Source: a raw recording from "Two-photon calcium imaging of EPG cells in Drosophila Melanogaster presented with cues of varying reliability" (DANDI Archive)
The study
The authors image EPG (head-direction) neurons in head-fixed adult Drosophila walking on an air-supported ball, to ask how cue reliability shapes the head-direction signal and how cues are combined and learned.

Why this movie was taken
It is one of many recordings with wind and/or a bright stripe as direction cues. This female (60D05/GCaMP7f) had a closed-loop cue, moving with her own turns: wind alone until 19.8 s (end of a 588 s block), then stripe alone, early in the session, before any cue conflict. GCaMP7f brightens with calcium, a proxy for activity. The protocerebral bridge runs across the frame; each half maps all directions. Top: fluorescence, mean of 12 planes. Bottom: rise above each pixel's 20th percentile in this clip. The clip is 59.46 s, 183 frames, about 0.33 s apart, each averaging 3 volumes; rotated, smoothed, rigidly motion-corrected in-plane. Leftover brain movement can show; bleaching is uncorrected; no scale. Ball heading (sampled every 1.5 s): within 5 degrees of start until 19.5 s, -59 at 21 s, -326 at 34.5 s, near -305 from 37.5 to 43.5 s, -370 from 48 to 52.5 s, -436 at the end.

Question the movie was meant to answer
How is EPG activity distributed along the bridge over time, and does it change with the fly's turning or the cue switch?

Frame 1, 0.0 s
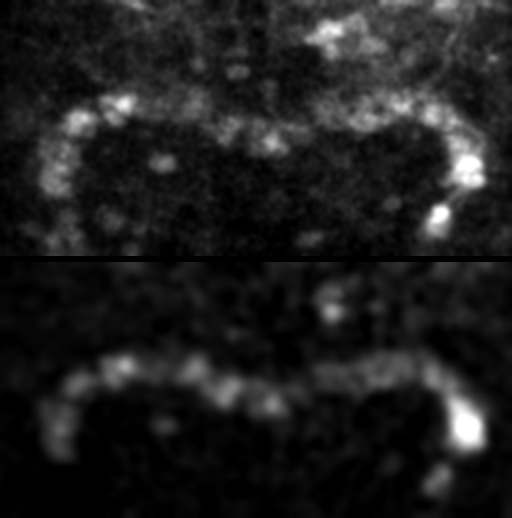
The EPG neurons, the fly's internal compass, fill the protocerebral bridge with their axon terminals, seen as a chain of beaded clusters (glomeruli) arching across the midline. From other work, each EPG collects input in a wedge of the ring-shaped ellipsoid body and sends its output to one bridge glomerulus. Recurrent excitation and broad inhibition keep one group of neighbouring cells active, a "bump". Because each half of the bridge maps all directions, the bump normally appears twice, roughly one half-bridge apart. Turning signals shift it, and sensory cues such as wind or a stripe anchor it. The recording asks whether the bump holds under wind, then moves with turning or with the switch to the stripe.

At present the fly faces a steady heading in closed-loop wind, and activity is lopsided. GCaMP7f is by far strongest near the lateral end of one half, while the opposite half carries only modest patches, including some near the midline. Those medial patches are where the matching peak should lie, so they are probably its weak partner, though similar patches farther out blur it. Since the strong peak survives baseline subtraction, it reflects raised calcium beyond uneven expression. One frame cannot show whether it is stable.

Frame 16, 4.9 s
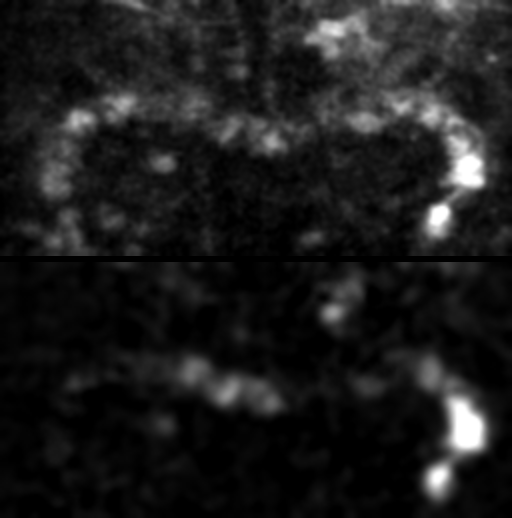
The compass holds its position while activity elsewhere in the bridge falls away. EPG terminals near the lateral end of one half stay strongly active throughout, as expected while the fly keeps a constant heading in the wind. A faint band of calcium along the rest of the bridge persists to about 3.6 s, then drops: the opposite half's lateral glomeruli go almost silent, as does much of the middle of the strong half. The patches running out from near the midline in the opposite half remain, which strengthens the case that they are the bump's weaker partner.

Because the main peak is maintained while its surroundings dim, bleaching cannot explain this. Probably broad inhibition now suppresses off-bump EPGs more fully, or a shared drive has fallen. Recorded heading is identical at every sample, so the fly may be standing and no turn accompanies the change. The outermost spot beyond the peak climbs steadily from about 1 s and more than doubles by 4.6 s. It lies outside the bridge's main arc, so it may be an EPG neurite or another cell instead of a broadening bump, and a small focal shift could contribute.

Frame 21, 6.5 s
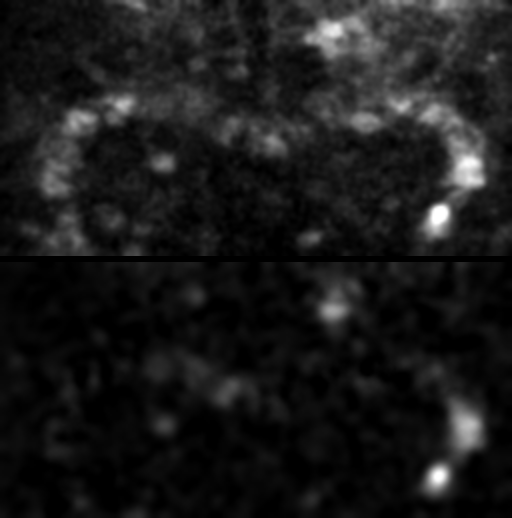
The compass keeps its position but loses strength. EPG calcium at the lateral peak slips after 5.2 s, partly holds through 6.2 s, then drops sharply by 6.5 s without moving to other glomeruli. The medial patches in the opposite half weaken at 5.2-5.6 s, partly recover, and fade again with the main peak, so the two vary roughly together. This supports their being two copies of one bump.

Heading is constant, so a weaker bump in the same place suggests less overall drive, not a change in encoded direction. In other work, EPG bump intensity rises with turning speed (PMC5440168), so weak drive suits a fly that is not turning. Heading was equally fixed before the drop, however, so a new pause is not an obvious cause, and forward speed is not given. The final drop rests on a single frame.

The outermost spot stays bright while its neighbour falls, which argues against a uniform loss of signal. It may belong to a different EPG group or be a neurite, and it does not look like part of the bump.

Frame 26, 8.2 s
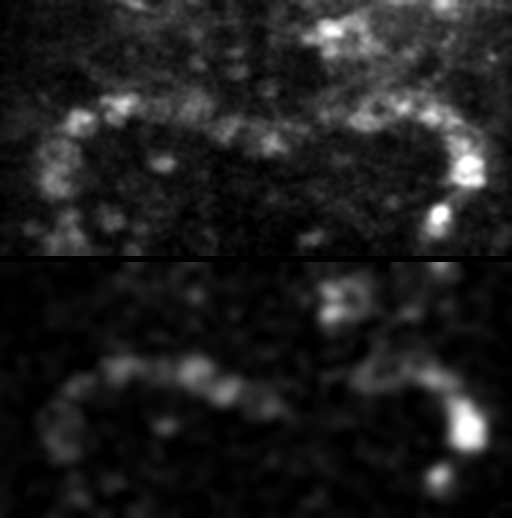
The compass regains strength at the same heading position. The drop at 6.5 s was real, because EPG calcium at the lateral peak stays low through about 7.2 s. It then climbs from 7.5 s and is strong again by 8.2 s, in the same glomeruli. Calcium also rises along much of the opposite half, most in the medial-to-middle glomeruli, so both copies recover together. This fits a return of shared excitatory drive to a stored position, perhaps from renewed walking, although speed is unknown.

The activity is not simply rescaled. The next glomerulus toward the midline joins the main peak, and in the opposite half the brightest patch now lies slightly farther out. These changes go the same way along the bridge, so the bump may be broadening or drifting slightly, but the main peak stays put and heading barely changes. The outermost spot dims as its neighbour recovers, strengthening the case that it does not simply follow the shared drive.

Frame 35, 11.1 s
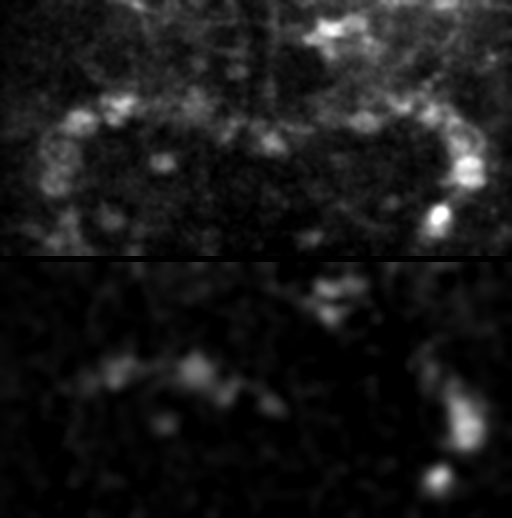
The compass keeps the same direction while its gain fluctuates. EPG terminals at the lateral peak stay strongly active through 9.1 s, dip at 9.8 s, recover by 10.1-10.5 s, then weaken again at 11.1 s. Each time calcium returns to the same glomeruli, as expected if recurrent excitation holds a stored position while overall drive varies. Heading is still nearly constant, so there is little turning signal to move the bump. Changes in walking could cause the swings, but speed is not given.

By 11.1 s activity in the medial part of the strong half has almost vanished, and the opposite half's lateral glomeruli have faded too. The opposite half's medial-to-middle patches persist, marking the second copy more clearly, although they fall less than the main peak, so the two copies do not scale exactly together. The peak still extends into its neighbour toward the midline, but neither copy progresses further, so the slight drift suggested at 8.2 s now looks less likely. The latest drop rests on one frame; the outermost spot again stays bright through it.

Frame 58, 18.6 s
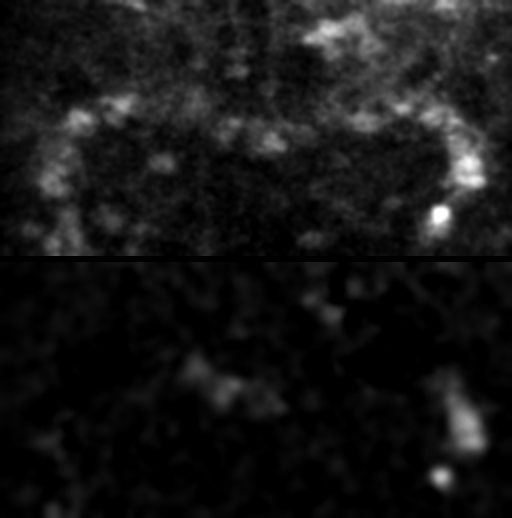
The compass goes through another weakening and recovery without changing direction, while its overall drive runs down. EPG calcium at the lateral peak stays strong through 13.1 s, with activity spreading faintly along the rest of that half at 11.8-12.4 s. It then falls to a low near 15.0 s, rebuilds in the same glomeruli by 16.7-17.6 s and eases again from 18.0 s. The opposite half's patches also dim most around 15.0-16.0 s and partly return, supporting two copies sharing one drive.

Activity averaged over the bridge is now only about a third of its level at the start, and the latest recovery is weaker than the last. Heading stays within 1 degree here, so a standing fly with fading drive is likely, although bleaching could add to the slow decline. The ring probably keeps its position through recurrent excitation, wind input or both.

The second copy has narrowed: its outer patches have faded, leaving the glomeruli nearest the midline. This reverses the outward shift seen at 8.2 s, so that was probably transient broadening. The outermost spot nearly disappears at 15.0 s, stays weak as the main peak recovers, then brightens by 18.6 s, again following its own time course.

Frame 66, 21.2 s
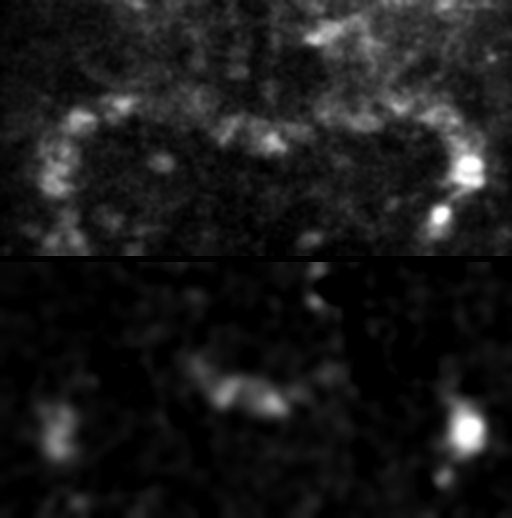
The compass becomes much more active and begins to shift as the fly turns. While heading is still steady, EPG calcium at the lateral peak sinks to a low near 19.6-19.9 s, and the wind-to-stripe switch at 19.8 s brings no abrupt jump. The peak climbs from 20.3 s, surges by 20.9 s and tightens at the outer end of its stretch. The second copy brightens and moves toward the midline, reaching it by 21.2 s, so both copies shift the same way along the bridge.

The opposite half's lateral glomeruli also light up by 20.9 s and strengthen. Because each half maps a full circle, the outermost and innermost glomeruli of a half are neighbours on the ring, so this is probably the second copy wrapping round as it nears the midline end.

Heading changes by 55 degrees between 19.5 and 21 s, and the bump shifts by roughly 70 degrees of the ring by 21.2 s, so turning signals probably push it nearly one for one. The surge fits movement-related drive, but onset of the stripe or loss of wind could contribute. The outermost spot stays dim, again not following the main peak.

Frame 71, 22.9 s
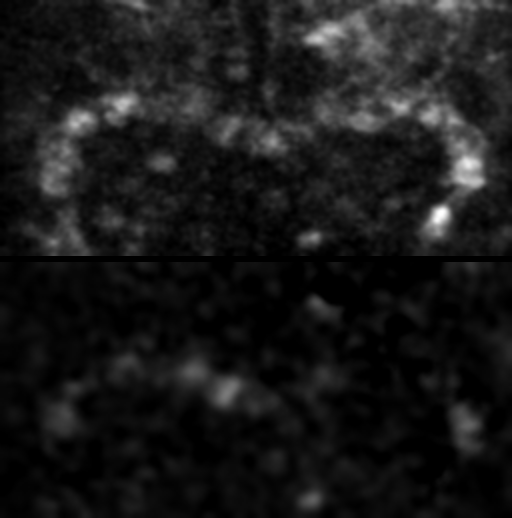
The compass loses its surge and stops following the turn. EPG calcium at the lateral peak stays very strong through 21.9 s, then drops steadily, leaving only a weak patch by 22.9 s. The second copy fades more slowly. Its patch at the midline dims most, so the remaining activity lies one or two glomeruli farther out in the opposite half, which partly reverses the displacement seen at 21.2 s.

The fly has not turned back: heading goes on from -59 degrees at 21 s to -92 at 22.5 s, the direction that pushed the bump forward. The bump therefore slips against the turn as its drive fades, so it is probably poorly anchored just after the cue switch. The fall in strength may reflect a brief drive wearing off, with GCaMP7f decay smoothing it; adaptation to the new stripe is also possible.

The opposite half's lateral glomeruli dim by 21.9 s, partly return, and weaken again by 22.9 s. Their activity fits the wrapped end of a bump that is still displaced but now weak. A separate spot outside the bridge, below its midline region, starts to brighten as the bump fades.

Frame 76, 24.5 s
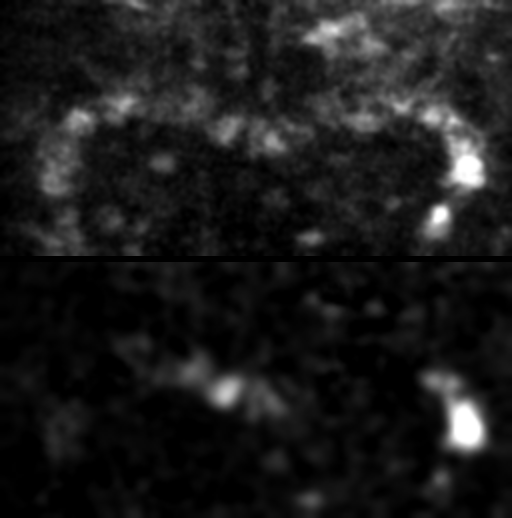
The compass rebuilds its bump close to where it sat in the wind, although the fly has kept turning. At 23.5 s weak EPG calcium is spread along nearly the whole bridge, so direction is briefly poorly defined. The lateral peak then climbs, steeply from 23.8 to 24.5 s, and the next glomerulus toward the midline joins in. The second copy sharpens in its medial glomerulus of the opposite half, with weaker activity at the midline.

As the peak grows, the opposite half's lateral glomeruli fade, together with the spread along the rest of the bridge. This fits recurrent excitation building a winning bump while broad inhibition suppresses the rest, and the loss of the wrapped end as the bump settles back toward its wind position. The quick recovery also makes lasting adaptation to the stripe an unlikely cause of the earlier drop; a fluctuating drive, perhaps from walking, fits better.

Heading is -121 degrees at 24 s, yet the bump lies only about 20 degrees of the ring from its wind position. The compass has therefore kept little of the turn, probably because the stripe has not yet anchored it or the wind-period direction still holds it.

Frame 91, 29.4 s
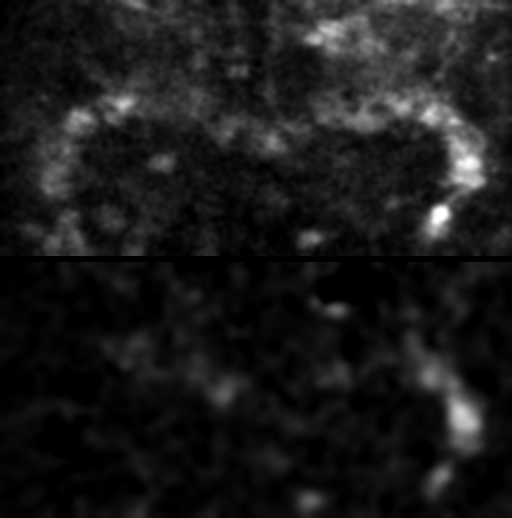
The compass holds a strong bump for about three seconds, then tips against the fly's turn and loses drive. EPG calcium at the lateral peak stays very strong from 24.5 to 27.8 s, with a robust second copy spanning the midline and the medial glomeruli of the opposite half until 26.8 s. From 27.1 s, while the peak is still at its maximum, its neighbour toward the midline brightens abruptly and the second copy loses its midline part and spreads outward. Both copies thus lean the same way along the bridge, opposite to the 21.2 s shift, by roughly 45 degrees of the ring. Both then fade from 28.1 s, leaving a modest lateral peak and a faint second copy at 29.4 s.

Heading moves from -107 degrees at 27 s to -143 at 28.5 s, a turn that should push the bump the other way. The small turn back of 18 degrees between 24 and 25.5 s comes too early and is too small. The lean is therefore drift, one-sided broadening or a pull by the stripe, not faithful tracking. The later fade occurs while the fly is still turning, so loss of turning drive does not explain it.

The outermost spot rises and falls roughly with the peak, starting later, so its earlier independence was not absolute.

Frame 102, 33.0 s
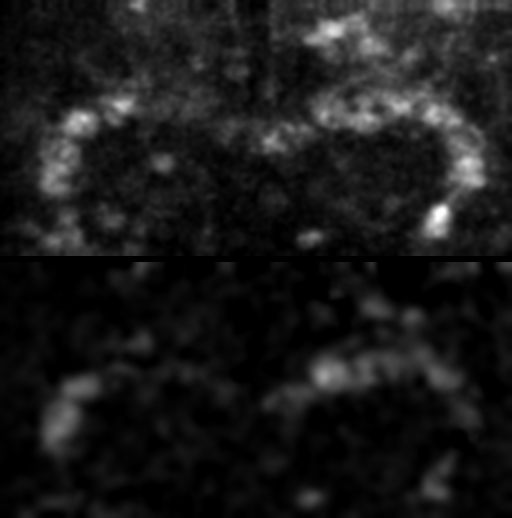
The compass holds its old direction until about 32.3 s, then moves to a new one. EPG calcium at the lateral peak recovers to a maximum at 30.7 s and remains fairly strong at 32.3 s. It halves at 32.7 s, when old and new sites are weakly active together, and by 33.0 s it has collapsed. The medial glomeruli of the same half and the lateral glomeruli of the opposite half are now active together. They lie roughly half a bridge apart, as expected for two copies of one relocated bump, so this is not just lost drive.

The second copy leans toward the midline from about 31.4 s, so it may have crossed while the main copy wrapped to the opposite lateral end, as at 21.2 s. But the strong half's middle glomeruli are already faintly active at 32.0-32.3 s, so opposite travel or a jump remains possible.

Heading passes -187 degrees at 31.5 s and reaches -267 at 33 s, over 50 degrees per second, the fastest turning so far. Turning input is therefore a likely driver. Yet the bump stayed near its wind site while the fly turned about 130 degrees between 21 and 31.5 s, so only this fast turn moved it far. The new bump is weak and broad, and rests on one frame.

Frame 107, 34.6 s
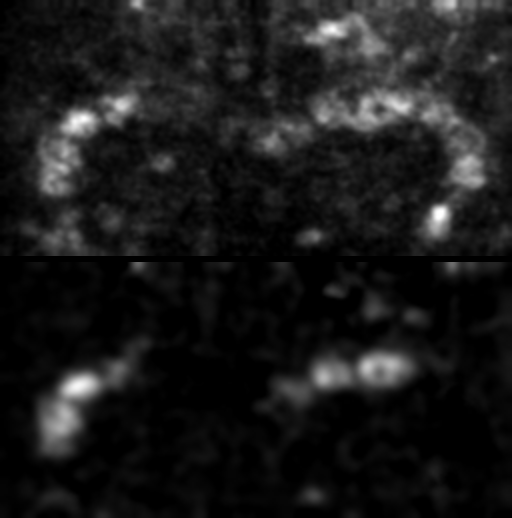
The compass consolidates its new direction and the bump keeps moving. By 33.3 s leftover calcium along the strong half's lateral stretch is nearly gone, so the relocation at 33.0 s was real. Two matched copies then build, probably as recurrent excitation reinforces the new position and broad inhibition clears the old one.

Both copies shift the same way along the bridge. In the opposite half, activity passes from the lateral end to its neighbour toward the midline, which leads by 34.3 s; in the formerly strong half it passes from a medial glomerulus to the next one out, which is stronger by 34.6 s. The earlier glomeruli stay active, partly perhaps from slow GCaMP7f decay. This continues the direction suggested at 31.4 s, favouring wrapping over opposite travel or a jump.

Heading reaches -326 degrees at 34.5 s, nearly a full circle, yet the bump sits well away from its starting glomeruli. The compass is probably lagging the turn or has changed its offset after the cue switch.

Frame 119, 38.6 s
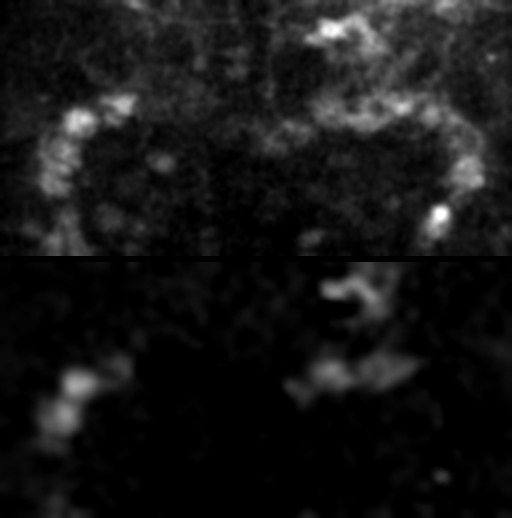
The compass settles on its new direction instead of returning to the old one. The same pairs of EPG glomeruli stay active for about four seconds, in the lateral part of the opposite half and the medial part of the formerly strong half, whose old lateral peak stays quiet. Sampled heading goes from -326 to -303 degrees by 36 s and then stays near -305, so recurrent excitation and the stripe could both hold the position. Simple lag behind the turn now looks less likely; incomplete tracking or a changed offset fits better.

Both copies weaken unevenly to 38.6 s. In the formerly strong half, balance shifts from the outer to the more medial glomerulus from about 37.6 s; in the opposite half, the lateral partner regains relative strength after 36.6 s. The bump shows no clear net rotation over the interval, and these changes come after the small turn back of 23 degrees has ended, so they do not match it. They are more likely fluctuations of a weakening bump while heading is fixed.

A structure outside the bridge brightens from 35.3 s, perhaps another neurite or a focal shift, which could also contribute to the bump's fading.

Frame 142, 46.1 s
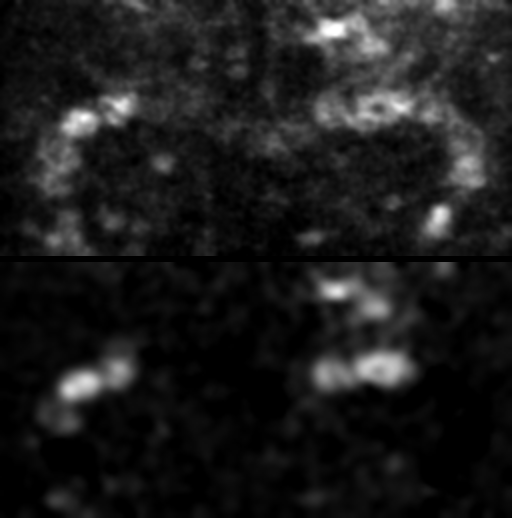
The compass holds its new direction while its drive wanes, then regains strength and moves on as the fly turns. After a brief rise at 39.5-40.5 s, EPG calcium fades in both copies to a low at 44.1-44.4 s, while sampled heading stays near -305 degrees through 43.5 s. The balance slips slightly back along the bridge from about 41.8 s, by about 30 degrees of the ring, so the position largely persists through falling gain, as it did in the wind.

From 45.1 s both copies brighten and shift the same way along the bridge. By 46.1 s, in the opposite half, the most lateral active glomerulus has dimmed as the next two toward the midline lead; in the formerly strong half, the patch nearest the midline goes quiet as the outermost active glomerulus becomes brightest. The shift builds over four successive frames, and opposite neighbours changing together argues against a focal shift alone.

Heading goes from -305 degrees at 43.5 s to -336 at 45 s and is near -366 by 46.5 s. The bump advances by about 60 degrees of the ring over the same turn, in the direction that accompanied the earlier shifts. Turning input therefore probably pushes it nearly one for one here, as movement raises its gain.

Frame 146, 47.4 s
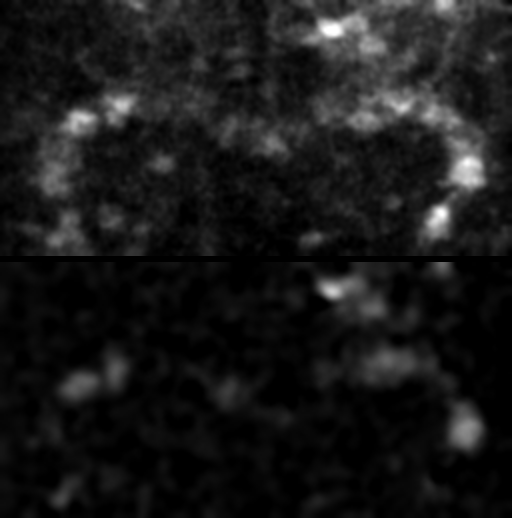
The compass begins to switch back toward its wind-period direction after the turn is nearly over. EPG calcium in both copies of the current bump fades from 46.4 s, and the formerly strong half's old lateral peak relights, faintly at first and then steeply by 47.4 s. A weak patch appears near the midline in the opposite half, where that peak's partner used to lie. Old and new positions are active together, perhaps because inhibition has not yet cleared the old bump or GCaMP7f decays slowly.

In the formerly strong half, activity also spreads weakly outward between the two sites, but the ground between them stays darker than either. The lateral site lights up as a separate patch, so a jump or a handover between two sites fits better than smooth travel.

Sampled heading changes by only 4 degrees between 46.5 and 48 s, from -366 to -370, so a concurrent turn cannot carry the bump across the remaining part of the ring. The fly now faces about 10 degrees from its starting direction, so a cue such as the stripe may be recalling the original position, or the bump may be catching up after lagging. This fits the original offset and weakens the earlier idea of a lasting offset change, though the newly lit peak must persist to confirm it.

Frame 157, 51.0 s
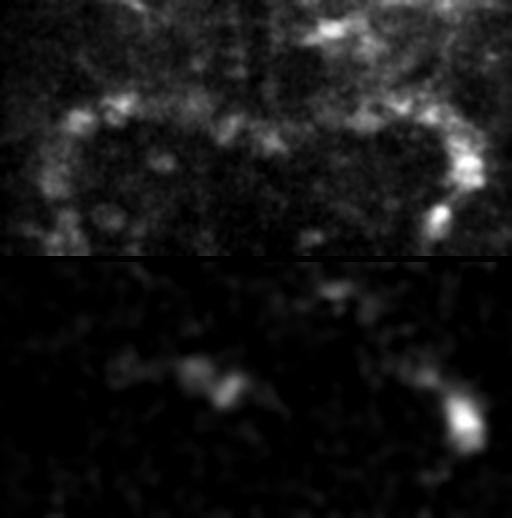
The compass completes its return to the wind-period direction, and the old bump loses the competition. EPG calcium at the formerly strong half's lateral peak persists throughout, while the previous bump's glomeruli, in the middle of that half and the lateral part of the opposite half, nearly fade by 49.0 s. The second copy sharpens in the opposite half's medial glomeruli, so the relit peak is a real relocation.

The win is not immediate. At 49.7-50.3 s weak activity returns in the old sites and the main peak dips; by 51.0 s the peak surges and most of that activity clears. This fits recurrent excitation and broad inhibition sharpening the bump as drive rises. Both copies also extend slightly back along the bridge, probably as broadening or a small drift.

Heading is -370 degrees at every sample from 48 to 51 s, so the contest is settled without a recorded turn. The fly faces about 10 degrees from its starting direction, so the original offset is largely restored under the stripe. The mismatch that built up during the large turn and lasted until this return was therefore temporary, not a lasting remapping.

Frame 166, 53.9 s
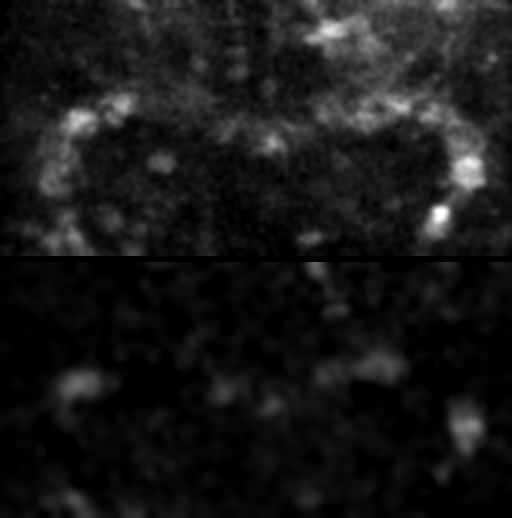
The compass sharpens its wind-period bump, then becomes unstable as the fly starts to turn. The inward spread of EPG calcium noted at 51.0 s clears by 52.3 s, so it was probably transient broadening. The lateral peak then persists, weaker than at 51.0 s, while its partner stays in the opposite half's medial glomeruli through 52.9 s.

From 53.3 s that partner fades, and by 53.6 s the opposite half's lateral glomeruli and the middle of the formerly strong half light up together. By 53.9 s they form a plausible pair near the sites used at 33-46 s, while the old peak dims but remains. Two directions nearly half a ring apart are thus active together as the competition tips.

Faint activity spans the midline between the partner's old and new sites, but it appears with the new pair, not before it, so travel is not favoured over a second bump arising in place. Heading goes from -370 degrees at 52.5 s to -398 at 54 s. This 28 degree turn runs the same way as before and probably triggers the change, but it is far too small to call for a shift of half the ring.

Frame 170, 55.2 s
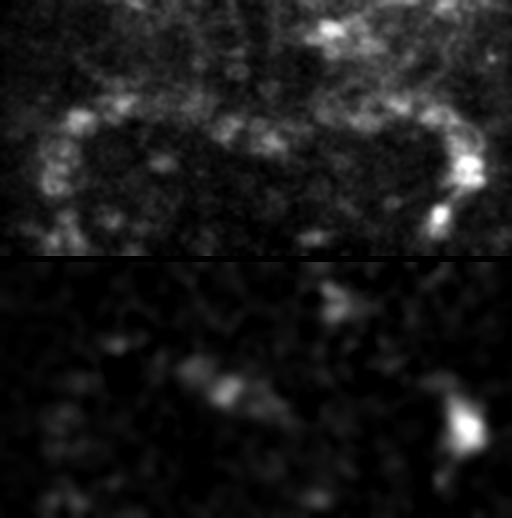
The compass briefly represents two directions, then falls back to its wind-period one. At 54.2 s the rival pair of EPG sites, in the lateral part of the opposite half and the middle of the formerly strong half, exceeds the weakened lateral peak. By 54.6 s that peak regains strength while the rivals and glomeruli around the midline stay active. By 54.9 s it surges and the rivals nearly vanish; its partner strengthens in the opposite half's medial glomeruli and persists at 55.2 s.

This looks like winner-take-all competition: with a weak bump, inhibition probably lets several sites coexist, until rising drive and recurrent excitation, perhaps helped by the stripe, tip the balance. The 53.9 s shift was therefore a transient excursion, not a completed relocation.

Heading makes a matching excursion, reaching -398 degrees at 54 s and returning to -372 by 55.5 s. A brief turn and turn back thus probably started and ended it, although the rival sites lie much farther round the ring than 28 degrees, so the compass did not simply track the turn.

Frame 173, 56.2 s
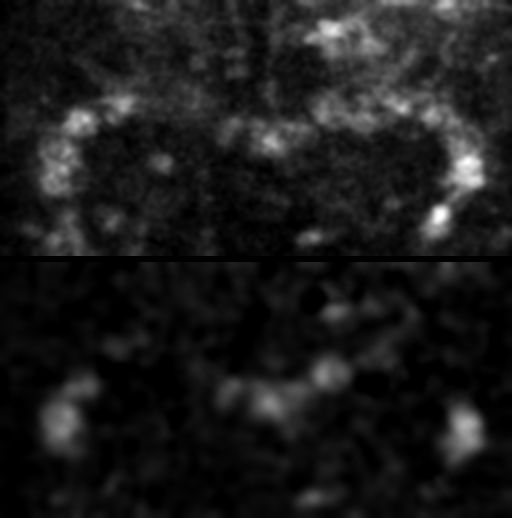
The compass leaves its wind-period direction again, and this time the bump can be followed as it moves along the bridge. EPG calcium at the lateral peak stays very strong through 55.5 s, then falls sharply by 55.9 s. Its partner shifts from the opposite half's medial glomeruli to the midline, with activity reaching the medial glomerulus of the formerly strong half, which is bright by 56.2 s. The opposite half's lateral glomeruli, first lit at 55.9 s, nearly match the old peak.

On the ring, the outermost and innermost glomeruli of each half are neighbours, and the two lateral ends encode nearby directions (PMC10881393). Activity at both lateral ends and across the midline is therefore best read as one bump straddling the wrap, not two rival directions. The persisting old peak is then mainly its trailing edge. This differs from 54.2 s, when the two sites lay nearly half a ring apart.

The bump moves by about 80 degrees, the same way as the earlier turn-linked shifts. Heading goes from -372 degrees at 55.5 s to -436 at 57 s, so turning input probably drives it, at roughly the expected size.

